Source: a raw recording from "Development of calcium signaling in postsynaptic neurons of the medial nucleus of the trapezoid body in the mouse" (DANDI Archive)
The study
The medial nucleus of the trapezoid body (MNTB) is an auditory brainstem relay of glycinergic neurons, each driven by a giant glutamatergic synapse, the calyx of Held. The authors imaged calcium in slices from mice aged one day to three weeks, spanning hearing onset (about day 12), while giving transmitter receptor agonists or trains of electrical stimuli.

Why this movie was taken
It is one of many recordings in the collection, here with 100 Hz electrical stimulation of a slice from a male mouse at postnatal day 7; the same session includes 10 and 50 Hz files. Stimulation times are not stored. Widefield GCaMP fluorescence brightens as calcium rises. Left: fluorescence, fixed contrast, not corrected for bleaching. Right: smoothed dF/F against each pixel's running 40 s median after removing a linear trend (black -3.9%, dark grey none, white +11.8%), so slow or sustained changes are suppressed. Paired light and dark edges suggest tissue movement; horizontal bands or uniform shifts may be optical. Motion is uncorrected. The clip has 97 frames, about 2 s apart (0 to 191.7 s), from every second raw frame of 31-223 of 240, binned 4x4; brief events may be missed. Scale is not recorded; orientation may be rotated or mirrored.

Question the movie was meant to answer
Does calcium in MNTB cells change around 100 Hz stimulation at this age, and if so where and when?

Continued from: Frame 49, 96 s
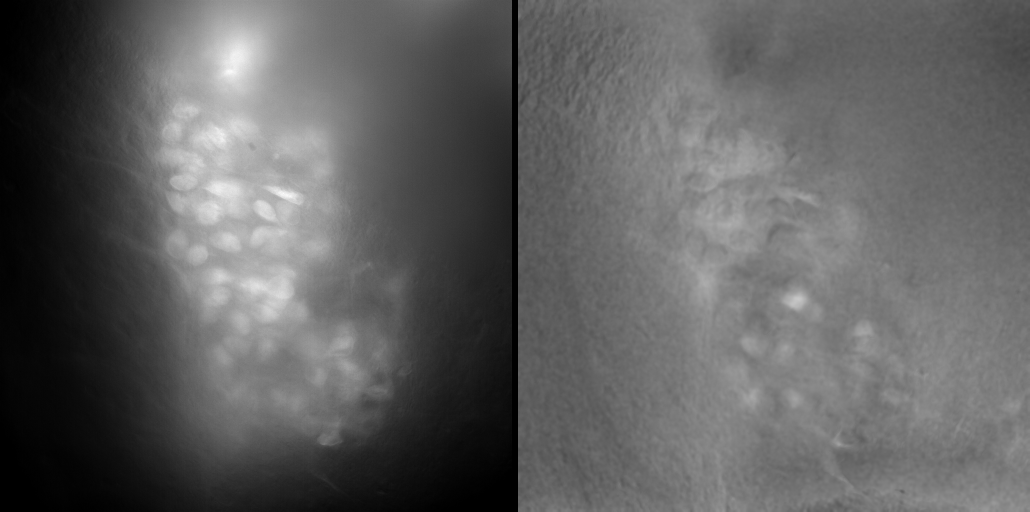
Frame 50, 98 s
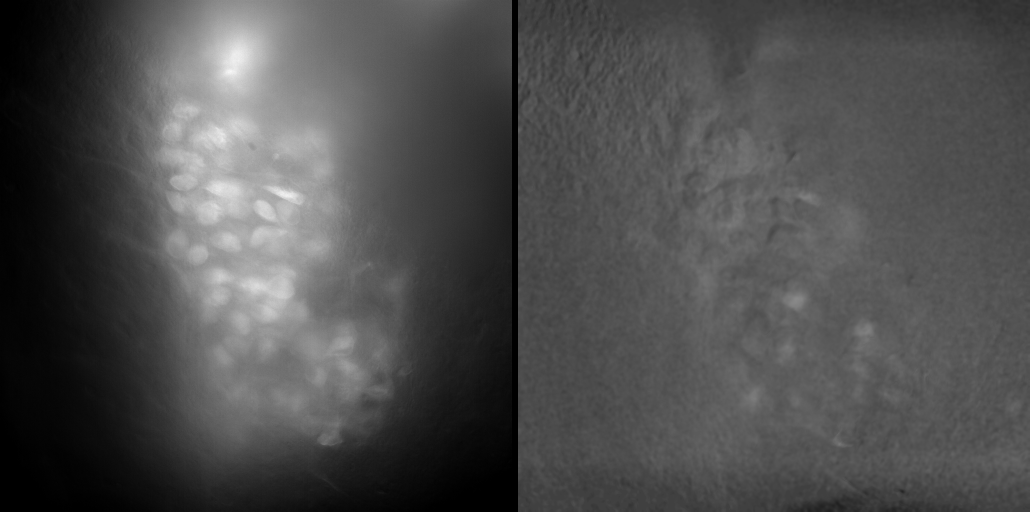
The calcium rise is now subsiding in most of the responding principal neurons, at different rates. The brightest mid-column soma has dimmed but stays filled, while the soma on the opposite flank keeps much of its contrast and now nearly matches it. The first flank soma has faded almost into its surroundings, as has one of the two weaker cells nearer the far end; the other persists faintly. The diffuse signal halves again in two seconds, to about 3% in the middle column, and cell-poor tissue falls with it. It keeps the smooth decline of a calcium transient, whereas the optical bands switch on and off from frame to frame.

The ordered fade without refilling fits clearance by pumps, exchangers and mitochondria after a single bout of entry. The slower cells may have taken up more calcium or cleared it more slowly, though focus could contribute. Some lightening lingers over the upper column and flank, where out-of-focus labelled cells probably lie. The elongated cell beside the spindle-shaped soma keeps a bright edge that still looks like displacement.

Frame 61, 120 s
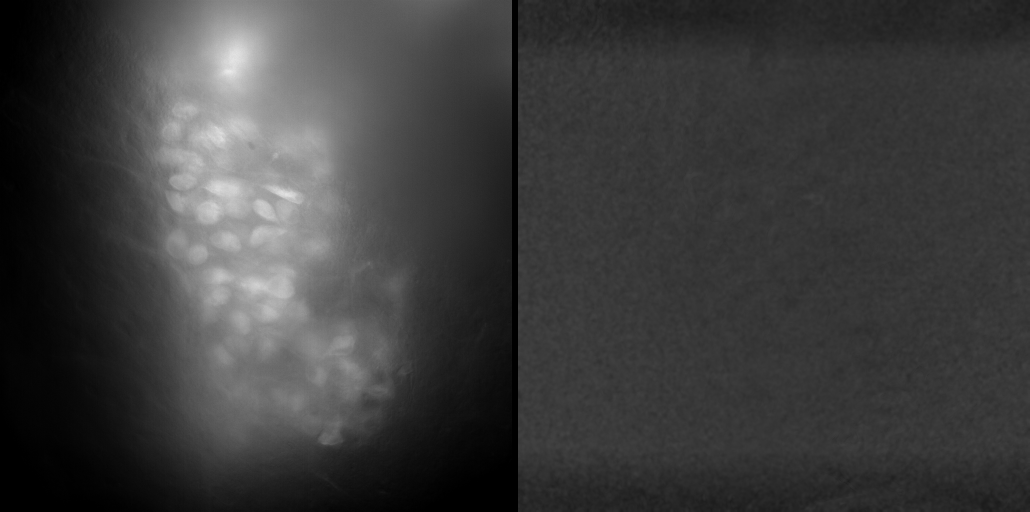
The responding principal neurons finish clearing their calcium load and return to quiet, with no second bout of entry by 120 s. Most of the remaining signal goes between 98 and 102 s, in the diffuse glow as well as in the somata. The brightest mid-column soma, the opposite-flank soma and a weaker cell toward the far end then leave faint traces to 106-108 s, and all are flat by 112 s. GCaMP's own decay is typically faster than this roughly 12 s tail, so slow extrusion by pumps and exchangers, or release from mitochondria, probably contributes. Slow drift of position and focus continues over the same seconds, however, and may lengthen the apparent tail.

One rounded soma in the upper column turns darker across its body at 108 s, weakens at 112 s and is gone by 116 s. A brief calcium undershoot is possible, but a small focus shift is likelier in a single cell that never clearly stood out.

The flat stretch could hide a sustained plateau, though raw soma brightness shows no obvious one. A single train beginning around 90-92 s accounts for the sequence, although the stimulus time itself is not recorded.

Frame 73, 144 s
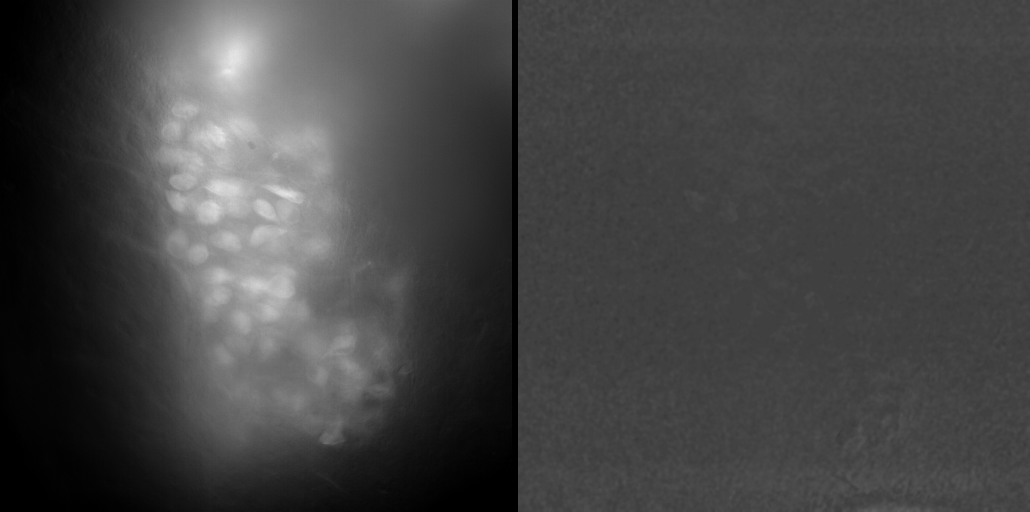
The principal neurons stay mostly quiet from 120 to 144 s, with no second shared bout of calcium entry, though the slice shifts once more. Dark crescents begin on many somata at 124 s, peak at 128 s and largely vanish by 132 s. The intense patch darkens over the same seconds, so this is displacement or focus change, not calcium falling in many cells at once. No comparable group of cells fills afterward, but this shift is only about a quarter of the 92 s jolt, so it is weak evidence about whether movement could mimic the filling at 94 s.

One rounded soma in the upper middle column is faintly lighter across its body from 132 to 140 s, without a clear dark partner, and nearly matches its surroundings by 144 s. A small spontaneous calcium rise is possible, but its weakness and timing just after the shift leave residual focus change just as likely. Faint edges near the far tip at 144 s suggest slight renewed displacement.

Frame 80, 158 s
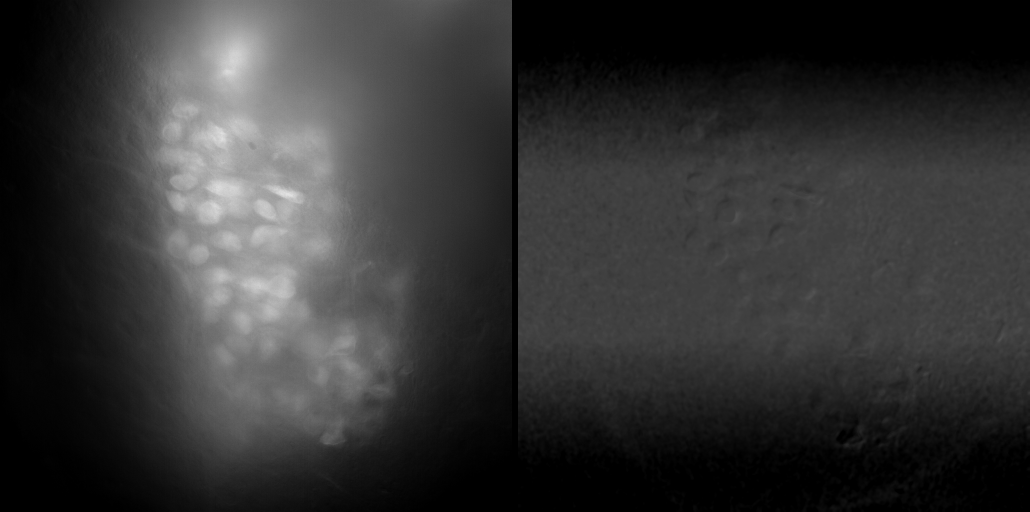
The principal neurons show no new calcium rise that fills their cell bodies; instead the slice creeps under them again. Displacement edges strengthen first around the far-tip soma at 146-148 s, then across the column to about 154 s, and ease only slightly by 158 s. Dark margins border the spindle-shaped cell and its neighbours while their cytoplasm stays nearly flat. A small light spot at the edge of a lower mid-column soma persists from 148 s without spreading, so local calcium entry is unlikely there.

A rounded soma in the upper middle column, probably the one I suspected of a weak calcium rise at 132-140 s, now carries a light edge around a flat or darker body, which makes movement the likelier cause of that earlier lightening.

From 156 s both ends lose light across cells and cell-poor tissue alike, so a response there could be hidden. The readable middle somata show no second recruitment. This creep is slow and only about a third of the 92 s jolt, so the lack of selective filling with it is only weak support for calcium at 94 s.

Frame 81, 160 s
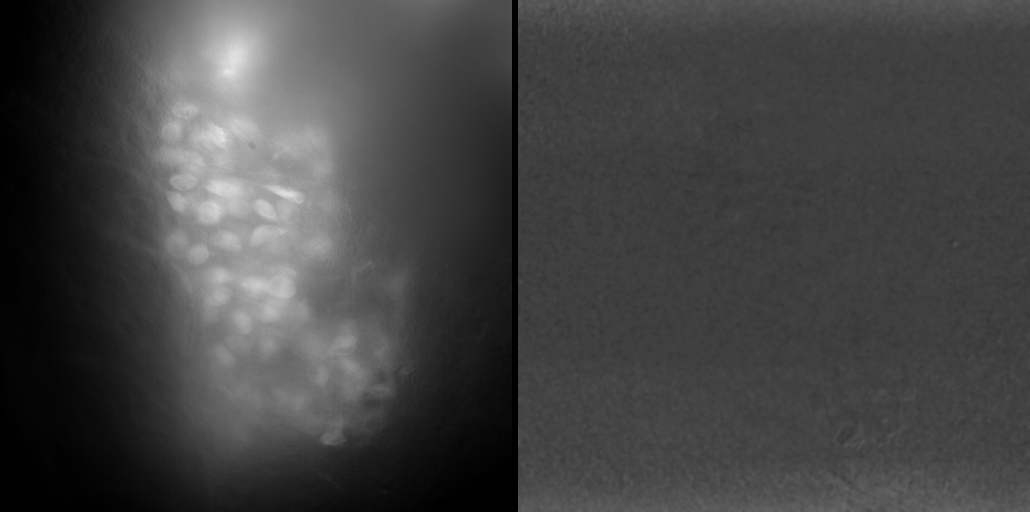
The principal neurons become readable along the whole column again by 160 s, and none has filled with extra calcium signal. Light returns at both ends across somata and cell-poor tissue together, even slightly overshooting at the extremes, so this is not synaptic. The cells that responded at 94 s kept a visible signal for several seconds, so a comparable bout hidden at 156-158 s would probably still show; a smaller or briefer one might not.

The slice also settles quickly: dark margins that built up over about ten seconds around the spindle-shaped soma and its neighbours nearly vanish within two, as does the small light spot on the lower mid-column soma. That shared disappearance supports displacement rather than local calcium entry there. Only the far-tip soma and its neighbours keep faint rims, the tip soma with a darker patch inside a lighter border. Residual defocus explains this better than a fall in its calcium.

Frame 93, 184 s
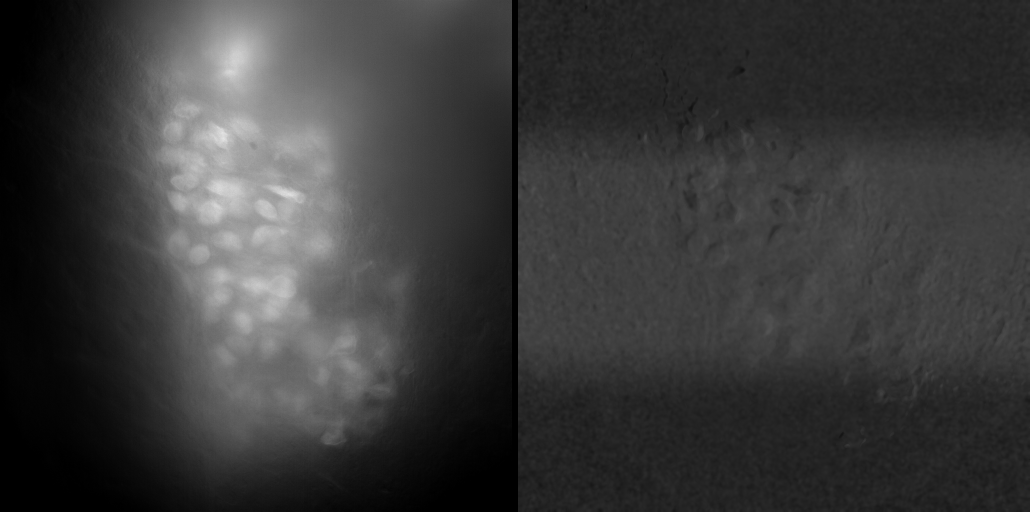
The principal neurons show no second bout of calcium entry from 160 to 184 s; the slice moves under them in two phases. By 164 s light margins appear on many somata, strengthen across the column and the far-tip group at 168-172 s, and mostly fade by 176 s without any cell body filling. From 180 s several upper-column somata darken instead, more strongly by 184 s, including a flank cell, a rounded cell and the elongated one beside the spindle-shaped soma.

Some of this darkening covers much of the cell rather than just its edge, so a fall in calcium is conceivable. No rise preceded it, however, and displacement edges appear nearby at the same time, so a focus change with movement in another direction is likelier. That also weakens the undershoot I considered at 108 s, when a similar soma darkened.

This second movement is more than half as large as the 92 s jolt, though slower, yet it brings no bright, selective filling and no rise across the middle column. Light at both ends falls, overshoots and falls again across cells and cell-poor tissue alike, so small responses there could be missed. The event that began at 92 s remains the only convincing calcium response.

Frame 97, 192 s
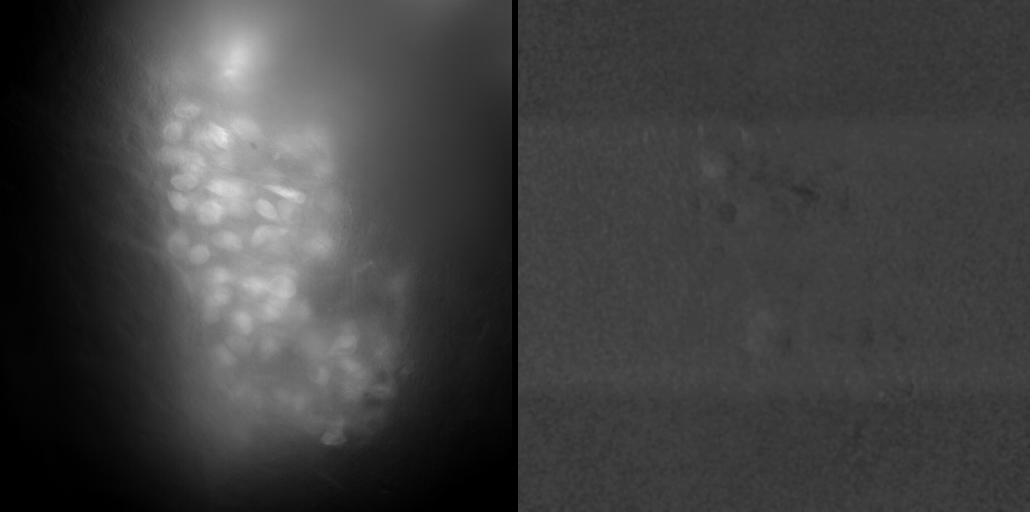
The principal neurons end the recording without a clear second bout of calcium entry, though a few cells now differ from their neighbours in opposite directions. The slice stops moving but keeps its displaced position from 184 to 192 s, and most displacement edges fade as the running baseline catches up. The spindle-shaped soma flattens, whereas its elongated neighbour and a rounded upper-column cell stay dark across much of their bodies. Meanwhile another upper-column soma lightens broadly from 188 s, and a diffuse patch in the lower middle column becomes faintly lighter by 190-192 s.

Weak spontaneous calcium entry could explain the light cells, but focus drift accounts for both signs: sharply focused somata dim as deeper or shallower ones come into focus. Light at both ends keeps fluctuating across cells and cell-poor tissue alike.

Body-wide lightening alone is therefore weak proof of calcium. The 92-98 s event is stronger evidence because it rose abruptly across the column, was largest in a few somata, decayed smoothly over seconds and began when comparable recordings also respond. A link to the 100 Hz train is likely, but without a stored stimulus time it remains an inference.

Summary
MNTB principal neurons convert powerful calyx of Held input into glycinergic inhibition. At postnatal day 7, a 100 Hz train could load their somata with calcium through spike-opened voltage-gated channels and NMDA receptors, while synaptic depression limits the load. From 0 to 90 s, no soma filled convincingly. Shared edge signals showed the slice shifting, and light losses (especially 26-34 s) hid cells and cell-poor tissue alike.

Between 90 and 92 s fluorescence rose across the field, by roughly 9% in the middle column, as the tissue jolted by under a tenth of a soma width. At 94 s the middle column reached about 12%, and two adjoining somata filled above that level, with weaker filling in a flank soma and another nearer the far end. The diffuse rise then halved about every two seconds. By 96 s most rims had faded, but several somata stayed filled, including one on the opposite flank. Most signal was lost by 102 s, soma traces lasted to 106-108 s, and the responders were flat by 112 s, consistent with calcium clearance. Later movements brought no comparable event. By 192 s a few somata were lighter or darker, probably from focus drift.

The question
Probably yes. Calcium rises once, starting between 90 and 92 s, peaking near 94 s, mostly gone by 102 s and flat by 112 s. The quiet frames at 90 and 120 s bracket it. The rise spans the column and blurs into surrounding tissue, and a few somata, mainly mid-column, on the flanks and toward the far end, exceed it. Somata that do not stand out cannot be called silent, because widefield blur mixes their signal with that of neighbours. Four other postnatal day 7 recordings from this collection, one of them of the same field, begin a similar rise at about the same time, which makes the stimulus the likeliest cause. Stimulus times are still missing, so the exact delay is unknown. Added light or focus change could alter the size. Sampling every 2 s, light losses and the running median could hide brief, small or sustained responses.

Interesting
1. A few somata rose above a broad, column-wide signal. They could have surviving, stimulated calyceal axons, stronger synapses, or simply lie nearest to focus. In the other recording of this field, two of these somata also stood out and others did not, so the set is not fixed. Confidence: moderate for selectivity, low for cause. Test: repeat timed trains with optical sectioning and recordings from bright and dim cells, then block glutamate receptors.

2. Responders faded at different rates: one mid-column soma fell quickly beside a brighter, longer-lasting one, and faint traces reached 106-108 s. Calcium load, buffering, extrusion or mitochondrial release may differ. Confidence: low to moderate, because drifting focus could lengthen the tail. Test: use motion-corrected fast imaging with a calcium-insensitive reference dye, then inhibit mitochondrial uptake or sodium-calcium exchange.

3. The jolt coincided with the onset. The other recording of this field brightened at the same time without such a jolt, so movement is not needed for the rise. The stimulus might move the tissue directly; cell swelling, to which stimulus-evoked optical signals in slices are generally attributed (PMC3585794), is another possibility. Confidence: high for coincidence, low for mechanism. Test: record stimulus times, repeat trains with tetrodotoxin, and move the slice deliberately without stimulation.

